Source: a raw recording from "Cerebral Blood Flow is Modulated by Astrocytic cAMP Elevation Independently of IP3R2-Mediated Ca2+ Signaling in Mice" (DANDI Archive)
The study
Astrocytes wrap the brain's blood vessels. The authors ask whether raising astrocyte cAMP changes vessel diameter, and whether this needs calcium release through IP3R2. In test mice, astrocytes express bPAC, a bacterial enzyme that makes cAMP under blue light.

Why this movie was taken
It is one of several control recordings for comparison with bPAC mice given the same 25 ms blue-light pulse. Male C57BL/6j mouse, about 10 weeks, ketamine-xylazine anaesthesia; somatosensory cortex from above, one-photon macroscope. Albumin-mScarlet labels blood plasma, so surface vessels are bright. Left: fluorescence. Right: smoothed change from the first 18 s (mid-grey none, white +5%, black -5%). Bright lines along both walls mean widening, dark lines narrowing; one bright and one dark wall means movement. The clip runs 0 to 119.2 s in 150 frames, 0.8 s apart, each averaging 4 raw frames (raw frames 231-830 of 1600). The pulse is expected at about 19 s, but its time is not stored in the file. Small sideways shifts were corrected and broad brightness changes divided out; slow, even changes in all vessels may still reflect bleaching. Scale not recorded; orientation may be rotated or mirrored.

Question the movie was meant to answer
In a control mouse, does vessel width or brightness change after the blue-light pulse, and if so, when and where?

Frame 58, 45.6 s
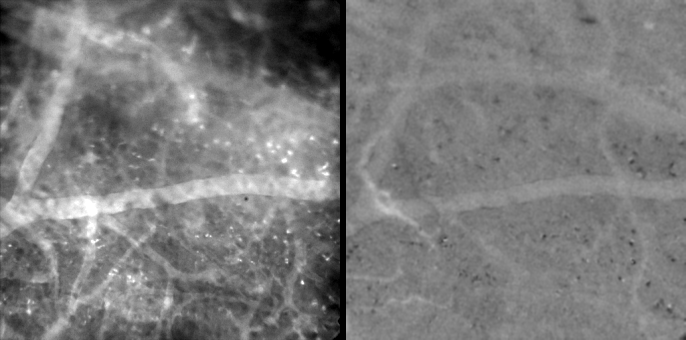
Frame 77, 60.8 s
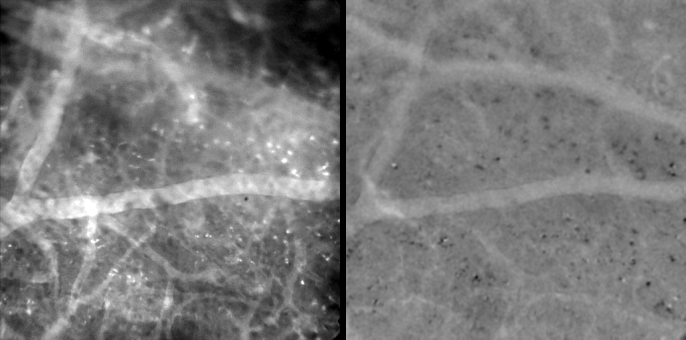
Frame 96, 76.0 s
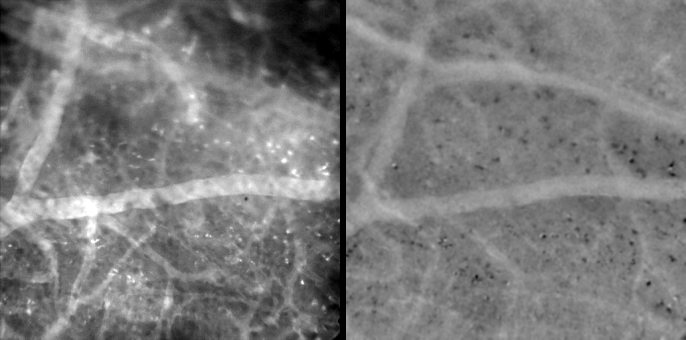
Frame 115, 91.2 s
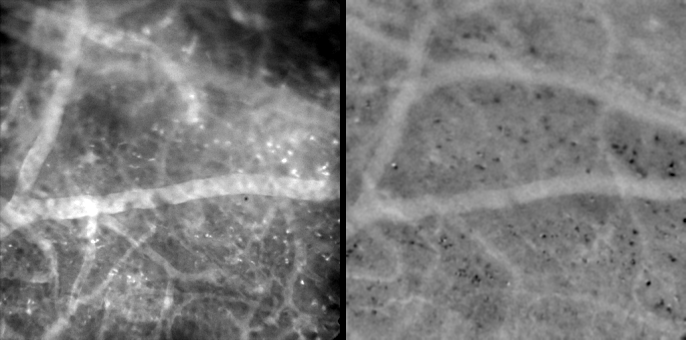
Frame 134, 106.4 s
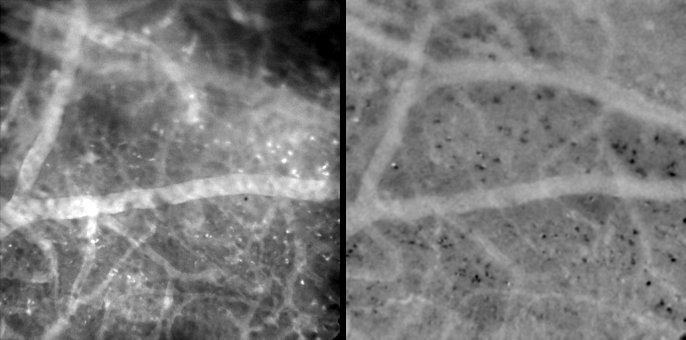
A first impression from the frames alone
Two limbs of one loop exchange plasma signal in antiphase and swap roles over about a minute. Seen: at 36.8 s the outer limb is bright while the inner limb is a sharp dark line. The contrast persists in weaker form to about 50 s. The notes record the reverse balance at 111.2-114.4 s and a swing back by 119.2 s, with a correlation of about -0.7. Established: red cells and plasma divide unequally at bifurcations, and network models can oscillate without any change in muscle tone. Inference: a self-sustained switch in red-cell partitioning, or reciprocal changes in tone, would both fit. A common light response, focus shift or bleaching would not produce opposite signs in neighbours. The period is slower than ordinary vasomotion of about 0.1 Hz.

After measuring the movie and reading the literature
Two sides of one small vessel loop alternate
In one small vessel loop near the brain surface of an anaesthetised control mouse, one side brightened with labelled plasma whenever the other dimmed, shifting at irregular times over two minutes, possibly because red cells were shared unevenly; seven comparison vessel pairs in other recordings did not clearly do this.

What was not tested comes first. Vessel diameter, hematocrit, red-cell speed, flow direction and depth cannot be measured here, and the source paper could not be opened. The cause is therefore an inference.

What is seen is one loop in one movie. Thin winding vessels, almost hidden in the plain image, appear when pixels are mapped by how much they fluctuate. Two limbs part and are joined again below by a short link, though a projection cannot prove the joins. Their plasma signals oppose: r = -0.83 after background subtraction and detrending, and -0.74 in the 124 frames not used to draw the paths. Without detrending, held-out opposition is weak (-0.29), because both limbs share a slow rise; for frame-to-frame differences it is -0.64. The same paths placed elsewhere give -0.24 to +0.29, and correcting for motion and sharpness leaves -0.81. Averaging frames cannot create opposite sustained changes in neighbours. Processing might add a little: a copy of the outer path on the far side from the inner limb also gives -0.34.

At about 35 and 116 s the opposite changes are of similar size; at 19 s they are not. From about 98 to 115 s the inner limb is the brighter relative to its start. The switches are irregular and no period is shown. Opposition precedes the blue pulse. The outer limb does rise at the expected pulse time, but activity then is not consistently raised across six movies.

The counts limit the claim. Seven limb pairs traced in five other movies gave none with detrended r below -0.5, and six were positive. A rough automatic search found 6 of 81 branch pairs opposed, in three movies, against 37 moving together. Exchange is thus not a general property of parallel limbs.

The best explanation remains a shifting division of red cells between the two limbs (about 60%): more cells in one limb displace labelled plasma and leave more in the other. Reciprocal tone is the main rival, since the walls cannot be resolved. A dural location is likely from appearance, and a related study made dural vessels visible through thinned skull. The link flickers independently of the limbs, which may mean intermittent flow.

The nearest paper opened, PMC6750893, describes negatively correlated daughter flows caused by alternating red cells; PMC9270315 models switching with a redundant vessel. What is left as new is a two-minute view of this exchange in one superficial loop: a modest case of a known kind.

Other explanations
1. Reciprocal or one-sided diameter (tone) change, which would also divert red cells: about 25%. For: wider limb holds more plasma; walls cannot be resolved. Against: fast opposite steps.
2. Two inflows with a shifting boundary between them: about 12%. For: upper and lower branches follow the inner limb. Against: the outer signal begins at the upper fork.
3. Movement of the layer or of one object with two edges: <2%. Shifts are about 0.02 px and r remains -0.81 after regression; the lines branch, include a ring and can both be bright.
4. Focus, bleaching or brightness division: about 1%. Translated paths show nothing similar. Against me: copies of the outer path shifted 20 px away on the opposite side from the inner limb also correlate negatively (-0.34), so surroundings or processing may add part; on the inner side -0.74 includes the inner limb.
5. Blue-pulse response: unlikely for the antiphase, which precedes it. The outer limb rises at 19.2-20 s (0.07 to 0.47%; pre-pulse SD 0.13), so a local response in this limb is not excluded. Across six movies activity at 18-20.5 s ranked 56, 5, 73, 84, 76 and 72 of 148.

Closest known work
Nearest: PMC6750893 (opened). Outflow velocities at a diverging bifurcation can be negatively correlated because red cells are distributed alternately; temporal fluctuations are said to be little known. Same: opposed daughters. Differs: velocity in cortical capillaries. Left as new: a direct view of irregular plasma-brightness exchange over two minutes in one superficial loop.
PMC9270315 (opened): model of a three-node network in which a redundant cross-vessel and unequal hematocrit splitting allow multiple states and oscillation; cites earlier oscillations in vivo and in vitro. Differs: theory, tumour motivated; no oscillation shown here.
PMC10487464 (opened): same label, thinned skull with dural vessels visible, arteriole diameters; no dural exchange in the passages read.
PMC9606131 (passages opened): the plasma label; red cells appear as dark gaps in capillaries.
PMC3938546 (passages opened): meningeal and cortical vessels separated; drug-evoked, not spontaneous, opposite changes.
PMC6941945, PMC7571285, PMC5114676 (abstracts only): red-cell phase separation in artificial networks.

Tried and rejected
Motion, sharpness and background as full explanations. Selection of paths on contrast frames as full explanation: held-out r -0.74. Trend order: no sign change. Period: not demonstrated. Lag: minimum at zero. Travelling front: none resolved. Shared pulse response across movies: not consistent. General rule that parallel limbs exchange: rejected by the seven comparison pairs. A check failed and was rerun as a check. Searches ran out at a check.
Excerpting and averaging: the clip is 119 s from a longer recording, so no period can be judged and 'first 18 s' is an arbitrary baseline. Averaging four raw frames could alias or blur the link flicker, but averaging one sample in time cannot give neighbours opposite sustained signs. Depth projection could overlay unconnected vessels, so the joins are apparent.

